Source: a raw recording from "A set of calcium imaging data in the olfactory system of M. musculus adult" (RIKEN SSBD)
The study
In vivo two-photon GCaMP imaging of sensory neuron cell bodies, their axon terminals in glomeruli, and mitral/tufted (M/T) cells, comparing activity during nasal airflow and during odors at several dilutions.

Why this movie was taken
It is one of many recordings, a full-field odor trial in a living, tracheotomized mouse. GCaMP3 (brighter when calcium rises) is in olfactory bulb M/T cells, inferred to be dendrites in glomeruli. Odor: guaiacol, 1:1000 inferred from the file name. Artificial sniffing, one cycle per 0.6 s (inferred). Stimulus times are not recorded; onset at about 55 s is inferred from other sampled trials of the series, offset unknown. Both panels show the same 509 x 509 µm field (1.99 µm per pixel). Left: fluorescence, gray. Right: dF/F against the 48-53 s mean, 4 µm blur: black no change, red +30%, yellow +80%, white +150% or more, blue -25%, cyan -50%. 88 frames, 0.429 s apart, 3-frame running mean, 39.9 to 77.3 s of an 81 s recording. No motion or bleaching correction; detector offset not subtracted. Single sniffs are not resolved; fast flicker or banding may be aliasing.

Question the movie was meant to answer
Does calcium signal in this field change around the inferred odor time, and if so where, when and in which direction?

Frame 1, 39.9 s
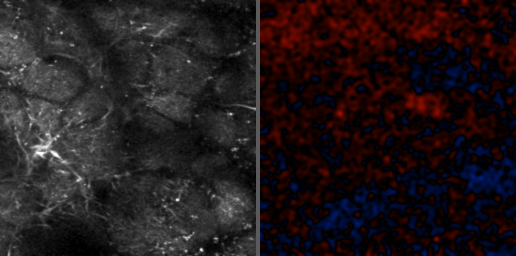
Mitral and tufted cells of the olfactory bulb each send an apical dendrite into a glomerulus, where it branches into a tuft and receives glutamate from sensory axons that all carry the same odorant receptor. GCaMP3 probably marks these tufts here: rounded patches of fine neuropil, about 70-120 µm across, sit between darker borders, as glomeruli should. Thick bright processes radiating from one knot are probably dendritic trunks, and the dark borders probably hold periglomerular cells and vessels that express no sensor.

In other work, M/T calcium reflects sensory excitation balanced against inhibition from periglomerular and short-axon cells, so an odor can raise it in some glomeruli and lower it in others. Airflow alone can also drive sensory neurons mechanically, so this pre-odor state under artificial sniffing is probably not silent. Guaiacol will test which glomeruli depart from that airflow-driven state.

About 15 s before the inferred onset, the network shows no strong glomerular response. Most dF/F differences are weak and patchy, with broad zones slightly above or below the later reference; these could be slow drift or sniff aliasing. One compact glomerulus-sized patch stands modestly higher, which may be spontaneous or sniff-driven activity in its tuft, though a single frame cannot establish that.

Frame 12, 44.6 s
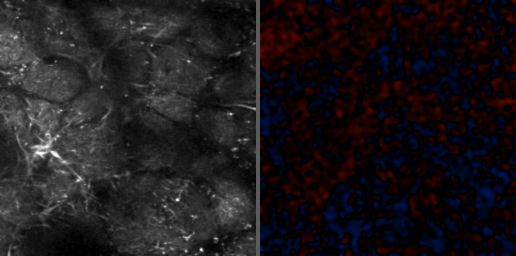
The mitral/tufted network holds its airflow-driven baseline, and no glomerulus starts a sustained response in the roughly 5 s covered here. The compact glomerular patch that stood about 10% higher at 39.9 s has faded within about a second. Its tuft may have fired a brief spontaneous or sniff-driven burst, but later flickers there are too weak to show that it recurs.

The broad weak zones change sign from one moment to the next: the glomeruli near the field's lower edge rise by about 3-5% within a second, then fall slightly below reference by 44.6 s. That makes slow drift, which I offered earlier, a poor explanation for these zones. Part of the flicker repeats about every 1.5 s, the period expected when 0.6 s sniffs are sampled every 0.43 s, and its phase shifts steadily down the field as a line scan would make it. It is strongest in particular glomeruli, including the bright lower-right one and one at the upper edge, so it probably reports sniff-locked tuft activity; the tissue shifts sideways by less than 0.2 µm. A guaiacol response should be larger and longer-lasting than this flicker.

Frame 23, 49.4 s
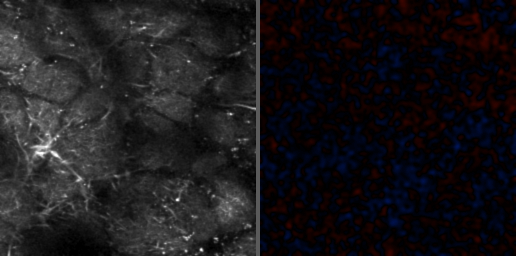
One mitral/tufted tuft probably fires a brief burst before the inferred odor onset. A patch about 40 µm wide in a dim glomerulus in the upper middle of the field is at baseline at 45.5 s, rises by 45.9-46.3 s, peaks at only about +12-15% at 46.8 s, weakens at 47.6 s and is back by 48.1-48.5 s. Airflow-driven input or spontaneous firing could cause this. The burst itself may be shorter than it looks, because GCaMP3 decays slowly and the running mean stretches it.

The round glomerulus to its left dips by about 3% at the same time. Lateral inhibition could do that, but the dip barely exceeds the flicker. Inside the lower-right bright glomerulus, a point-like rise of about 12% lasts from 45.5 to about 47.6 s, perhaps a single process or small cell.

By 49.4 s the field is flat, partly because this moment lies inside the reference window. Confinement to a glomerulus, which I listed as a mark of the guaiacol response, therefore does not identify it alone; timing and duration must.

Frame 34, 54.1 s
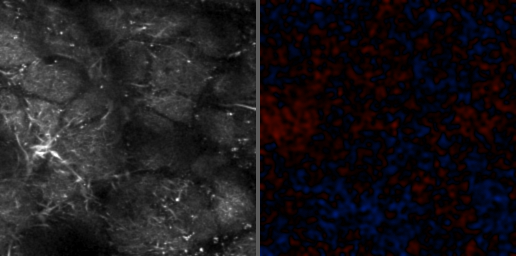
The mitral/tufted network is still near its airflow-driven baseline, with weak activity in individual tufts and no sustained response. The moderately bright glomerulus right of centre moves only about 3% above reference at 50.6-51.1 s and 3% below it from 51.9 to 53.2 s, which is within the earlier flicker. The dim upper-middle glomerulus that burst at 46.8 s rises faintly, by about 5-6%, at 52.4-52.8 s and is flat again by 53.6 s. These changes roughly follow glomerular outlines, so weak tuft-specific input is plausible, but at this size neither is a clear event.

At 54.1 s, tufts at the left edge, just above the bright dendritic knot, stand about 5% higher, having begun to rise at 53.6 s. This could be early odor-driven excitation, since onset is only inferred, but one brief rise this small cannot be separated from spontaneous or airflow-driven activity. Glomeruli near the lower edge dip weakly, no more than their earlier flicker, so lateral inhibition is not established.

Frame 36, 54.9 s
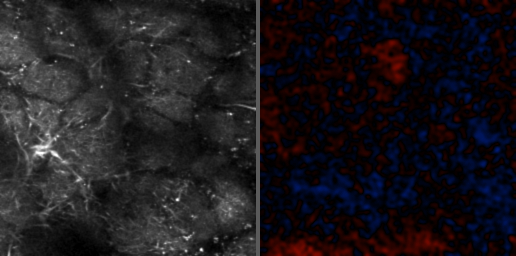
The mitral/tufted tuft of the dim upper-middle glomerulus is becoming active again, close to the inferred odor onset. It has no distinct peak at 54.1 s, stands out weakly at 54.5 s and reaches only about +8-10% at 54.9 s. Guaiacol-driven receptor input could cause this, but the same tuft burst to a similar size at 46.8 s without odor, so only a larger or longer rise would distinguish the two.

At 54.9 s calcium signal also rises along the lowest edge of the field, by about 10% toward the lower left, absent at 54.5 s. This strip crosses glomerular borders and is nearly straight. The sniff-locked flicker shows that lines are scanned downward, so this is probably a fast, widespread response caught only by the last lines and spread earlier by the running mean. Sniff aliasing remains possible, but the tissue has not shifted measurably, so movement is unlikely.

The left-edge rise fades to about 2-3%, weakening my suggestion of early odor excitation there. Weak dips elsewhere remain within flicker, so inhibition is not shown.

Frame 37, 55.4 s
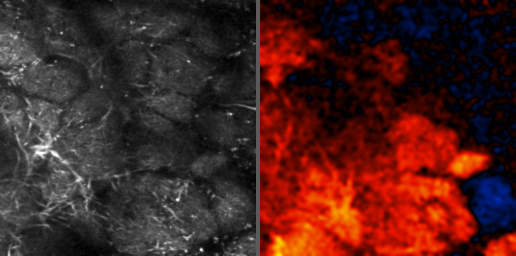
Odor-driven excitation probably now reaches many mitral/tufted tufts at once. Within 0.43 s, glomeruli across the lower and left parts of the field rise by about 15-45%, most strongly near the lower edge. A small glomerulus at lower right, barely visible before, rises by about 45% and now stands out in raw fluorescence. Trunks branching below the bright knot also gain calcium, consistent with excitation reaching the dendrites that feed these tufts.

The response is selective: the upper-right glomeruli and the round upper-left one stay near baseline, as expected if their receptors bind guaiacol weakly or inhibition offsets their input. The bright lower-right glomerulus, one of the most strongly sniff-locked before odor, dims by about 10% within its own outline, beyond its earlier flicker. Lateral inhibition of airflow-driven activity is plausible, but reduced sensory input is at least as likely: in other work, suppressed M/T calcium nearly always came with reduced glutamate input [PMC8059884].

The lower-edge strip at 54.9 s now looks like this response's leading edge, spread early by averaging. The upper-middle tuft has grown only to about +13%, so its rise still cannot be attributed to guaiacol.

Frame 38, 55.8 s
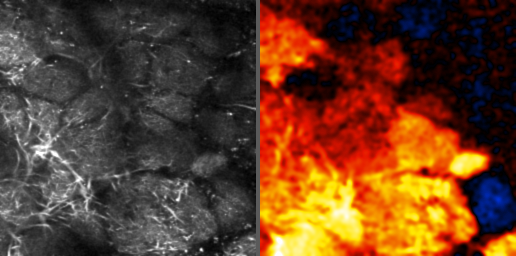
The odor-driven excitation deepens in the mitral/tufted tufts that had already begun to respond. In 0.43 s, calcium signal more than doubles across the lower glomeruli, to averages of about +60-100%. The small lower-right glomerulus reaches about +95%, and the upper-left edge tufts climb to about +37%. Continued receptor input and GCaMP3's rise could both contribute, while the running mean spreads a steeper onset over neighbouring frames.

The central glomerulus, near baseline before, now rises by about 25%. It may receive weaker or later input, though out-of-focus light from active dendrites could add to this diffuse signal. Trunks near the bright knot rise above the surrounding neuropil, so the dendrites themselves are probably active.

The round upper-left glomerulus stays near baseline beside rising neighbours, which argues against a field-wide brightness artefact. The lower-right glomerulus stays about 11% down as excitation grows around it, which fits lateral inhibition but does not prove it. The upper-middle tuft nearly doubles to about +23%, clearly past its pre-odor burst while the glomerulus to its right stays near +4%, so guaiacol is now probably driving it too.

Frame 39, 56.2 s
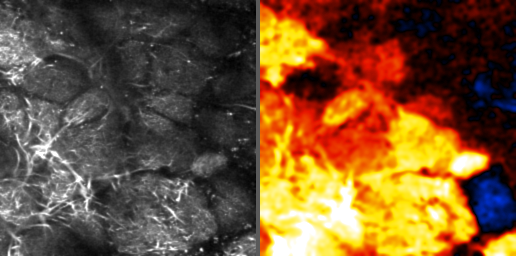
Guaiacol probably recruits another glomerulus with a delay. The mitral/tufted tuft of a small oval glomerulus, just below the unresponsive round upper-left one, jumps from about +20%, barely distinct from its surroundings, to about +55%, filling its outline. Its sharp border supports later input to this tuft over the out-of-focus light I allowed for the central rise, though the haze around it stays ambiguous. Its rise lags the lower glomeruli by roughly 0.5-0.8 s, about one sniff cycle, and it did so equally in a second guaiacol trial of this field, so the delay is a property of this glomerulus. Perhaps its receptors bind guaiacol more weakly and need another sniff, or early inhibition held it back. A process-like strand beside it also gains calcium.

Early responders keep climbing: the small lower-right glomerulus and the brightest lower-left tufts reach about +130%, and the upper-left edge tufts about +70-85%. The suppressed lower-right glomerulus holds near -13% rather than deepening much, so its inhibition or loss of input does not track the growing excitation around it. A glomerulus at the right edge now dips by about 5-10% too. The upper-middle tuft climbs on to about +34%.

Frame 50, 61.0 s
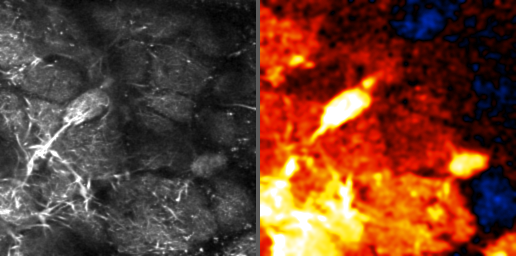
Guaiacol activity splits into a sustained, delayed response and fading early ones. The oval glomerulus's mitral/tufted tuft passes about +150%, the ceiling of the display, by 57.5-58.0 s; raw fluorescence peaks at about 58-59 s and has slipped only slightly by 61.0 s. The trunk linking it to the bright dendritic knot brightens by about 85%, so calcium rises in the apical dendrite, probably through spikes spreading along it. A roughly 20 µm body at the opposite pole also activates, perhaps a tufted cell soma. Such a strong response makes weak guaiacol binding, which I suggested for its delay, less likely; release from inhibition or slow build-up of excitation fits better.

The glomerulus right of centre drops from about +75% to +45% between 57.1 and 58.0 s, then declines more slowly. The upper-left edge and large lower tufts also weaken, while the lower-left and small lower-right ones stay high. The upper-middle tuft peaks near +40% at 56.7 s and settles near +20%, too long for its earlier kind of burst. Receptor adaptation or growing inhibition could explain this mixture.

A glomerulus at the upper edge falls about 5-9% by 57.5 s and stays low, so suppression is now probable at a second site; the lower-right one eases from about -12% to -8%, and the right-edge dip persists near -5%.

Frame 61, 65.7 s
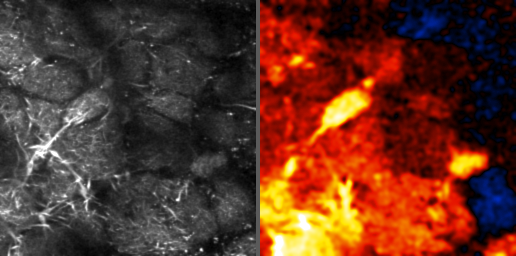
Excitation is waning gradually across the responding mitral/tufted tufts, but none of the strong responders has returned to baseline. The delayed oval glomerulus's tuft fades from about +135% to +95%, so its plateau has ended. The lower-left and small lower-right tufts, which had stayed high, now weaken too, to about +75%, and the large lower tufts slip to about +40%. GCaMP3 normally decays faster than this, and the excited tufts carry the roughly 1.5 s ripple of sniff-locked activity more strongly than before odor, so the dendrites are probably still receiving input with each sniff. Receptor adaptation, growing inhibition or slow odor clearance all fit the waning, and no sharp offset is visible.

Decay differs between neighbours: the large central glomerulus holds near +30%, while the one to its right falls to about +13%, exposing their border. The upper-middle tuft also holds, at about +20-25%. The round upper-left glomerulus instead creeps from about +10% to +17%, so it may be a weak late responder rather than an unresponsive one.

The suppressed lower-right glomerulus eases to about -4% around 62-63 s and dips again to about -9% by 65.7 s, a swing hardly larger than its flicker.

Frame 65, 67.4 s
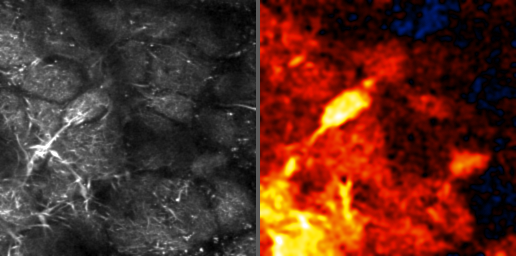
Odor-driven drive to the lower mitral/tufted tufts probably begins to withdraw at the end of this interval. The responses hold nearly steady through 67.0 s. By 67.4 s the small lower-right glomerulus falls from about +70% to +43%, and the large lower tufts lose signal with it, from about +40% to +24%. The neighbouring suppressed glomerulus, already easing since about 66 s, moves close to baseline. Opposite changes argue against a uniform brightness shift and fit odor offset, with loss of excitation and recovery of the suppressed site together.

The oval glomerulus's tuft does not fall but rises slightly, from about +86% to +95%, and the round upper-left glomerulus from about +18% to +24%. The lower-left tufts weaken only in part, so withdrawal is uneven, perhaps because recurrent excitation outlasts sensory input or their receptors unbind guaiacol slowly. The upper-edge glomerulus stays partly suppressed.

The tissue shifts sideways by less than 0.2 µm, so movement is unlikely to cause the step, and GCaMP3 can follow it: in other cells its signal decays within a few tenths of a second [PMC4630588].

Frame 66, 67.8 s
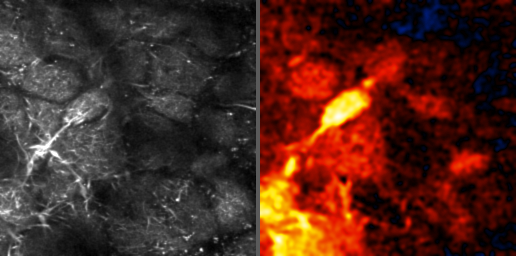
Excitatory drive to the lower mitral/tufted tufts is still withdrawing, so odor offset, about 12 s after the response began, is now the likeliest cause of the step at 67.4 s. The large lower tufts drop from about +24% to near +9%, leaving a few thin processes active, and the small lower-right glomerulus falls to about +28%. The suppressed glomerulus below it crosses to about +7%, as expected if inhibition lifts or airflow-driven input returns when odor stops. Fine dendrites keep their place in raw fluorescence, so movement does not explain these changes.

Offset is not uniform. The oval glomerulus's tuft and its trunk, and the lower-left tufts, stay strongly active, while the upper-edge glomerulus remains slightly suppressed. Lingering receptor activation or recurrent excitation could sustain the active tufts.

The round upper-left glomerulus climbs from about +24% to +30% as the tissue around it dims. Its sharper outline supports a response of its own rather than haze from neighbours, and its faster rise just as others withdraw suggests release from inhibition at offset.

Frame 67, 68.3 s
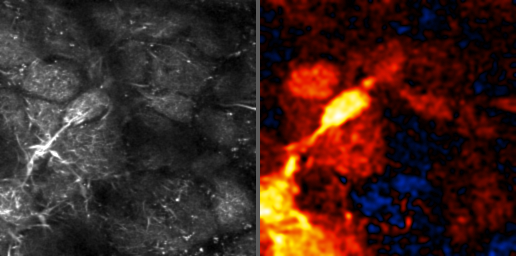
Mitral/tufted tufts in the lower centre have now lost their odor-driven excitation and overshot, sinking about 5% below their pre-odor reference. The small lower-right glomerulus falls from about +28% to near +5%, and the branched process left of the large lower tufts loses most of its signal, leaving one active spot near its base. This continued fall supports offset. The undershoot could reflect lingering inhibition or adapted receptors giving less airflow-driven input; it slightly exceeds the earlier flicker there, but it needs to last.

The upper-edge glomerulus, suppressed until 67.8 s, now recovers to near baseline, slightly later than the lower-right site, which already stands about 8% above its reference. Both are as expected if inhibition lifts or airflow-driven input returns at offset.

The oval glomerulus with its trunk barely changes and the lower-left tufts gain about 10%, so persistence is specific to each glomerulus. The round upper-left glomerulus reaches about +35%, double its level before the probable offset, as its surroundings darken. Scattered light is therefore an unlikely source; an offset response, perhaps by disinhibition, is more likely.

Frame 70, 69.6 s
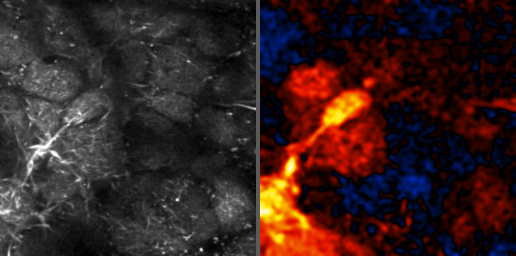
Mitral/tufted excitation is now draining from tufts that outlasted the probable odor offset, while the tufts that fell first stay below baseline. The oval glomerulus's tuft declines smoothly from about +97% to +60% together with its trunk, and the lower-left tufts weaken more slowly. Residual receptor input, fading recurrent excitation and GCaMP3 decay could all contribute. The elongated glomerulus right of centre nearly returns to baseline and the upper-middle tuft falls to about +10% by 69.1 s, whereas the large central glomerulus loses little. The short bright element below the knot does not fade at all, edging up from about +100% to +107%.

The lower-centre undershoot has lasted through all 1.3 s at about -7 to -8% and spreads slightly leftward, making momentary flicker unlikely. The upper-left edge, an early responder, joins it from 68.7 s. Lingering inhibition or adapted receptors giving less airflow-driven input remain plausible, but slow drift could contribute too.

The formerly suppressed lower-right glomerulus instead stays above reference, by about 5-10%, and a process at the right edge rises by about 17%. Both did so after offset in a second guaiacol trial, so a modest rebound from inhibition or returning airflow-driven input is probable.

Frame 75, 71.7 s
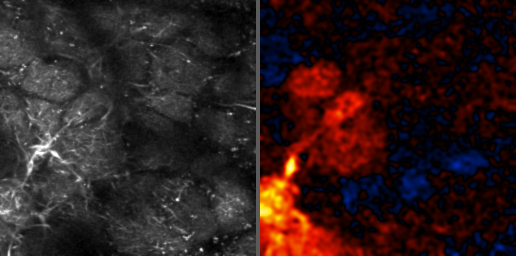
Mitral/tufted activity in the delayed oval glomerulus is now shutting down, about 3 s after the lower tufts lost their drive. Its tuft falls smoothly from about +60% to +25%; its trunk fades in parallel, and the small body at its far pole loses most of its signal. Such coordinated decay fits spiking winding down in one group of cells, with residual receptor input or recurrent excitation running out; GCaMP3 decay alone would probably be faster.

The lower-left tufts decline far less, and the short element just below the bright knot stays near +100% while the oval glomerulus's trunk dims. It is a spindle about 12 µm wide and 25-30 µm long with a dimmer middle, drawn out into a process toward the lower-left tufts, so it may be a tufted cell body whose nucleus excludes the sensor. It therefore probably belongs to different cells, perhaps those serving the lower-left tufts.

The undershoot shrinks at the upper-left edge and breaks into compact patches in the lower centre. Another patch, from 70.4 s, fills the small lower-right glomerulus, which sinks to about -7%. Adaptation of early responders or local inhibition fits this better than uniform drift. The suppressed-then-rebounding lower-right glomerulus drifts back toward baseline, so its rebound was brief.

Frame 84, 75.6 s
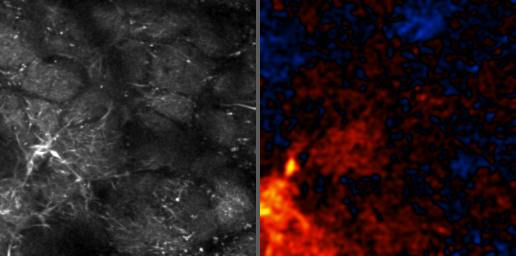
The delayed and late mitral/tufted responses now end one by one. The round upper-left glomerulus's tuft holds a weak rise through 72.6 s, loses about half of it by 73.0 s and blends into its surroundings by 73.4 s. Its drive may stop quickly, but the same tuft faded more gradually in a second guaiacol trial. The oval glomerulus's tuft declines gradually and has no distinct peak by 75.2 s. Its trunk then lies near baseline too, so firing in those cells has probably returned to its pre-odor level.

The large central glomerulus stays near +12%, and the lower-left tufts and the spindle-shaped body below the knot fade only slowly, to about +45% and +65%, perhaps through lingering receptor input or recurrent excitation.

The lower-centre undershoot largely recovers, as expected if inhibition or adaptation wears off, though the small lower-right glomerulus stays about 7% low. The upper-edge glomerulus dips again from 74.3 s, by about 6-10%. Coming over 6 s after the probable offset, this is probably a separate slow fluctuation in airflow-driven activity or focus. It makes the size of the earlier odor-time dip uncertain, though not its recovery within a second of offset, which also occurred in the second trial.

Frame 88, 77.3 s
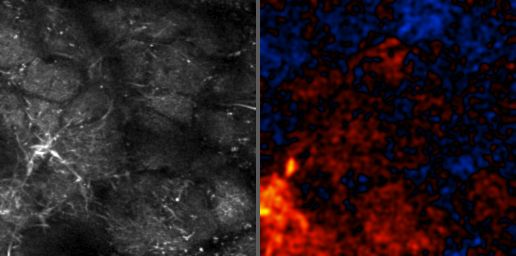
The mitral/tufted network is mostly back to airflow-driven fluctuation, though one group of cells remains active about 9 s after the probable odor offset. The large central glomerulus holds near +13% until about 76.4 s, then falls to roughly +8% and loses its clear outline, so its lingering excitation is probably ending.

The dim upper-middle tuft rises gradually from 76.4 s to about +10% at 77.3 s. Like its burst at 46.8 s, this comes without odor, so spontaneous or sniff-driven firing is likely, and the weak start of its rise at 54.9 s could have been the same; its larger, 12 s long response was not. The large lower tufts also move slightly above reference at the end, past their earlier undershoot, but by little more than flicker.

The lower-left tufts and the spindle-shaped body below the knot fade slowly and still stand near +40% and +55%. Persistent receptor input or recurrent excitation could sustain them. A second guaiacol trial began at the same raw brightness and ended similarly raised, so the signal recovers between trials and a lasting focus shift is unlikely. The upper-edge glomerulus stays about 10% low, which is easier to explain by slow fluctuation or focus drift than by odor-driven inhibition.

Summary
Each mitral or tufted cell sends an apical dendrite into one glomerulus, where sensory input and local inhibition set the calcium in its tuft. From 39.9 to 54.5 s, tufts showed only weak activity: a ripple locked to artificial sniffing, and a burst of about +12-15% in one dim glomerulus at 46.8 s. Excitation spread through lower and left glomeruli between 54.9 and 55.8 s. An oval glomerulus followed roughly 0.5-0.8 s later, passed +150% by 58 s and lit up its dendritic trunk. The dim upper-middle glomerulus joined with a sustained +20-40%. Three glomeruli fell slightly below baseline. Early responses waned at different rates. At 67.4-68.3 s the lower tufts lost their drive, probably at odor offset, and dipped about 5-8% below reference for several seconds. At that moment the round upper-left tuft doubled to +35% and the suppressed lower-right one rebounded to about +8%. The oval tuft and its trunk faded to near baseline by about 75 s, and the round tuft ended near 73 s. The lower-left tufts were still about +40% at 77.3 s.

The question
Yes: calcium changes strongly around the inferred odor time, and the movie shows this clearly. The increase begins at 54.9-55.4 s in lower and left glomeruli, reaches the oval glomerulus by 56.2 s and is extensive at 61.0 s. By 68.3 s it is restricted to some glomeruli. Most change is upward. The lower-right glomerulus falls to about -10 to -13% from 55.4 s and recovers near 67-68 s; smaller decreases, about -5 to -10%, occur at the upper and right edges, and the upper-edge one is less secure because it returns at 74-77 s. A second guaiacol trial of the same field repeats the onset, the oval delay, the odor-time decreases, the offset step and the slow lower-left decay, nearly frame for frame, so these are stimulus-locked. Attribution to guaiacol itself is still partial, without recorded stimulus times or a blank-air control. Inhibition cannot be separated from lost input, and the unsubtracted detector offset makes percentages underestimates.

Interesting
1. Glomerulus-specific timing. The oval tuft started about one sniff later and outlasted its lower neighbours by several seconds, in both trials. This could reflect slow receptor unbinding, recurrent excitation or early inhibition. I am confident of the difference, not the cause. Imaging sensory terminals and M/T tufts together, at several dilutions, would show whether input is also late and prolonged.

2. Suppression where airflow drive was strong. The lower-right and upper-edge glomeruli that dipped were among the most strongly sniff-locked before odor, and both recovered at offset, the lower-right one with a rebound. Loss of airflow-driven input or local inhibition could do this; in other work suppressed M/T calcium usually came with reduced glutamate input [PMC8059884]. I am fairly sure the suppression is real, but unsure of its source. Blank air, local GABA-receptor block and terminal imaging would test it.

3. Opposite steps at offset. The round upper-left tuft crept up during odor and then doubled as its neighbours fell, in both trials, which suggests disinhibition. The oval tuft and its trunk faded together, while a spindle-shaped element below the knot, perhaps a tufted cell body, stayed high with the lower-left tufts. They probably belong to different cells. Tracing them in a z-stack or filling single cells would decide.

